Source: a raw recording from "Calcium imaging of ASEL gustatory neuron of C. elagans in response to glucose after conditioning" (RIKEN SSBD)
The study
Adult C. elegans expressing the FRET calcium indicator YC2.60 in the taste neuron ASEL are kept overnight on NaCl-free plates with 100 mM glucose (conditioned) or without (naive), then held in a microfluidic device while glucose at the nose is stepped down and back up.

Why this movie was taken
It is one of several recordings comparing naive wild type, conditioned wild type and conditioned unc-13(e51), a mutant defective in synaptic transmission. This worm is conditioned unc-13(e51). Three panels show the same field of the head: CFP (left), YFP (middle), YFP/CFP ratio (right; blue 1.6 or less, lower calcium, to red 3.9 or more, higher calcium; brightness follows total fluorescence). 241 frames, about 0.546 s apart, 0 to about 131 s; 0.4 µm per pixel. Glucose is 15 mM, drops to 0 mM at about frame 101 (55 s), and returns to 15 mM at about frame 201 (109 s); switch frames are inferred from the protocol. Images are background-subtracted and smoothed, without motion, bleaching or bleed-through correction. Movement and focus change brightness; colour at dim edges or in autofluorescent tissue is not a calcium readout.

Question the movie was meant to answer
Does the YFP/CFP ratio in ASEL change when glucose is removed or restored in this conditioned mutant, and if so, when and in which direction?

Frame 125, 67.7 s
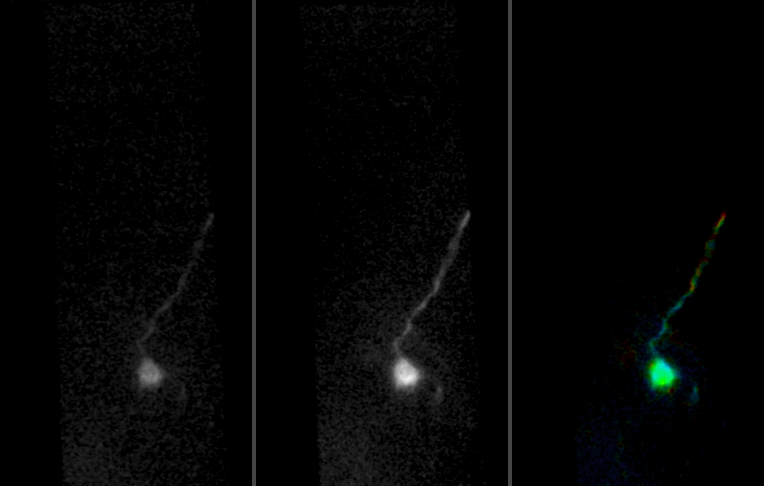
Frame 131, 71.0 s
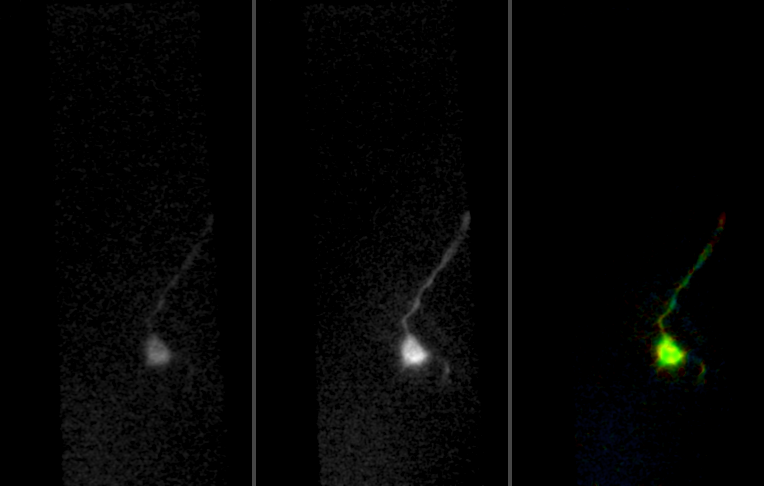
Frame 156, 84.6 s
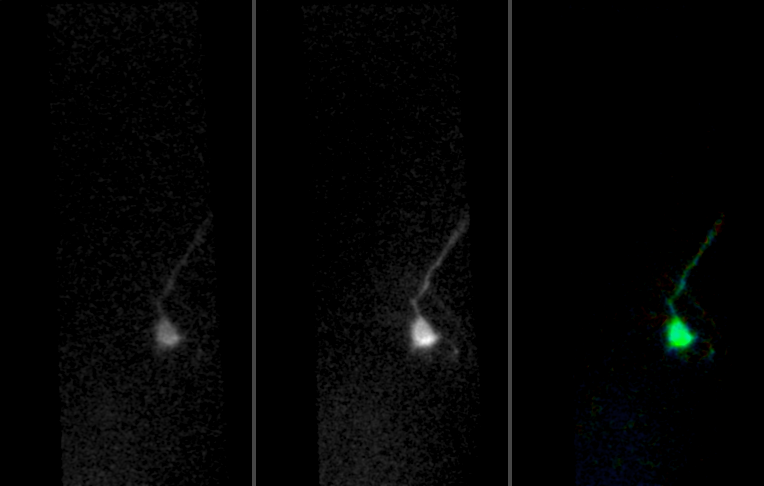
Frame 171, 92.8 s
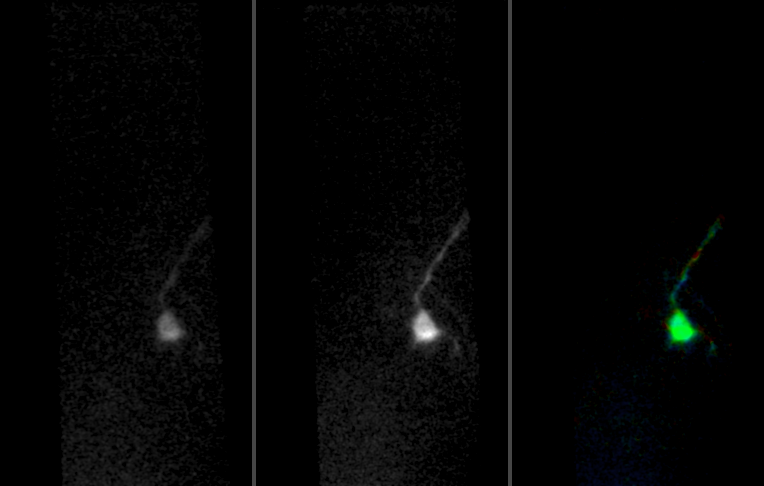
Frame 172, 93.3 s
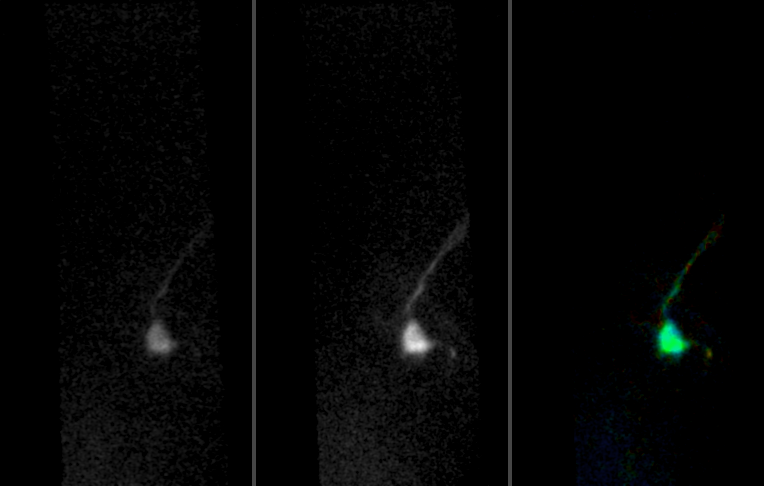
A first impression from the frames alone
ASEL fires repeated discrete calcium pulses while glucose is simply absent. Seen: after the first off-response has recovered, the whole-soma ratio rises again to about 3.4 (69.3 s), 3.8 (87.9 s) and 3.6 (101.0 s), with CFP dimming and YFP brightening and the dendrite following. No stimulus change is scheduled, and no comparable pulse occurs in the 55 s before removal. Inference: glucose absence may shift ASEL into an excitable, bursting state rather than a graded tonic one. Other work reports all-or-none salt-evoked depolarization in ASEL, so regenerative pulses are plausible, but voltage is not measured. The summary says most sibling recordings stay raised instead, so this may be an unusual firing mode of one worm.

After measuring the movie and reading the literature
Taste neuron re-fires repeatedly while glucose is gone
In one mutant worm a taste neuron that switches on when sugar is removed returned to its resting level and switched on again three times before the sugar came back; one sister worm of three did something similar but less cleanly, and whether the neuron or the fluid at the nose caused it was not tested.

First, what is missing: no flow dye, voltage or egl-19 test exists for these recordings, so cause is untested. Also against a simple story, one of the two worms that fully restart has fast rises before glucose is removed.

ASEL is a C. elegans taste neuron that turns on when glucose falls. In this glucose-conditioned unc-13 mutant, three further activations (3 of 3 reported) occur while glucose is nominally zero. The YFP/CFP ratio peaks at 4.3 after removal, recovers to about 2.5, then reaches 3.4, 3.8 and 3.7. Four-frame rises are 0.8-1.4, against at most 0.3 before removal. CFP falls by a quarter each time; YFP clearly rises in two. Soma and proximal dendrite change together, with no order resolved. Local background subtraction leaves the trace unchanged. A looser peak rule also finds one smaller, slower bump before removal.

Full recovery followed by fast re-activation occurs in 2 of 4 unc-13 worms opened and 0 of 2 wild types. A third unc-13 worm dips to 35% of its response and rises once, passing only the looser threshold; the fourth holds a plateau and begins to fall before the nominal return. Two wild types are too few to make this a mutant trait, and naive unc-13 was not recorded.

The movie shows one field in one focal plane, smoothed over 0.9 px and 2.5 px for the ratio. Smoothing cannot create multi-second whole-cell changes, and the pulses occur when the cell is still. Switch times are inferred from the protocol, which does not affect pulses well inside the window. Averaging works the other way: the published mean would hide unsynchronised pulses.

The main rival is glucose at the nose. The worm retracted as the first response decayed and re-extended as the first extra pulse began. The other two pulses start without a jerk, a later retraction gives none, and ratio change does not correlate with speed. Flow changes without movement remain possible. I give cell-intrinsic restarting about 50% and altered glucose about 35%.

The source paper, PMC10503759, states that calcium stayed high in low glucose and plots averages; no pulses are described in the passages read. PMC6401061 reports all-or-none ASEL depolarization to salt, sustained rather than repeated. What is left as new is repeated restarting in constant zero glucose, not found in searches.

Next: score all 39 recordings with the fixed rule, add a flow dye and sham switches, and reduce egl-19 in ASEL.

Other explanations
1. Glucose at the nose changed (flow wobble, or nose withdrawn into older fluid): about 35%. For: first response decays during the retraction (107-115); first extra pulse begins as the worm re-extends (121-127); nothing in the file reports flow. Against: the pulses at 159 and 184 start without a jerk; the retraction at 171-173 gave no pulse; the soma sat equally far back at frame 1 (y 326 against 333 and 330) without a pulse; no speed correlation. Flow change without movement is not excluded. 
2. Spontaneous ASEL fluctuation that does not need glucose absence: about 10%. For: UNC13_4 before removal; the bump at frame 53 here. Against: 0 fast rises before removal in 5 of 6 movies. 
3. Mechanical drive: at most the pulse at 126, about 3%. 
4. Motion or focus artefact: about 2%. 
5. Network input: low given unc-13(e51), but peptides and gap junctions remain. These probabilities are judgements.

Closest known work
PMC10503759 (opened in passages): the source experiment; average stays raised, pulses not described in what I read. 
PMC6401061 (opened in passages): nearest mechanism; all-or-none, EGL-19-dependent ASEL depolarization to NaCl increase, continuing through the stimulus. Same neuron and switch-like activation; differs in stimulus, in voltage being measured, and in being sustained rather than repeated. 
PMC8429449 (opened in passages): ASEL transients to NaCl up-steps and desensitization; repeated firing not in the passages shown. 
PMC7704255, PMC9120479 (abstracts only): action or plateau potentials in other worm neurons and ASE. 
PMC6705685: not in the open collection. 
Left as new: full recovery and repeated re-activation of ASEL during nominally constant zero glucose, in 2 of 4 unc-13 worms opened.

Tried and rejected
Mask, fixed disc, local background subtraction: same pulses. Duplicate frames: none. Soma speed or direction as common cause in the zero-glucose window: no correlation above time-shifted controls in any of 6 movies (lowest shift p 0.11); a coarse test that does not exclude a motion link for the pulse at 126. Dendrite leading soma: unresolved. Equal all-or-none amplitude: not supported. Strict confinement to the glucose-free period: holds in this worm for fast rises, fails in UNC13_4 and under the looser peak rule here. 'One worm only': weakened, not refuted by much: one clear sibling, one threshold-dependent.

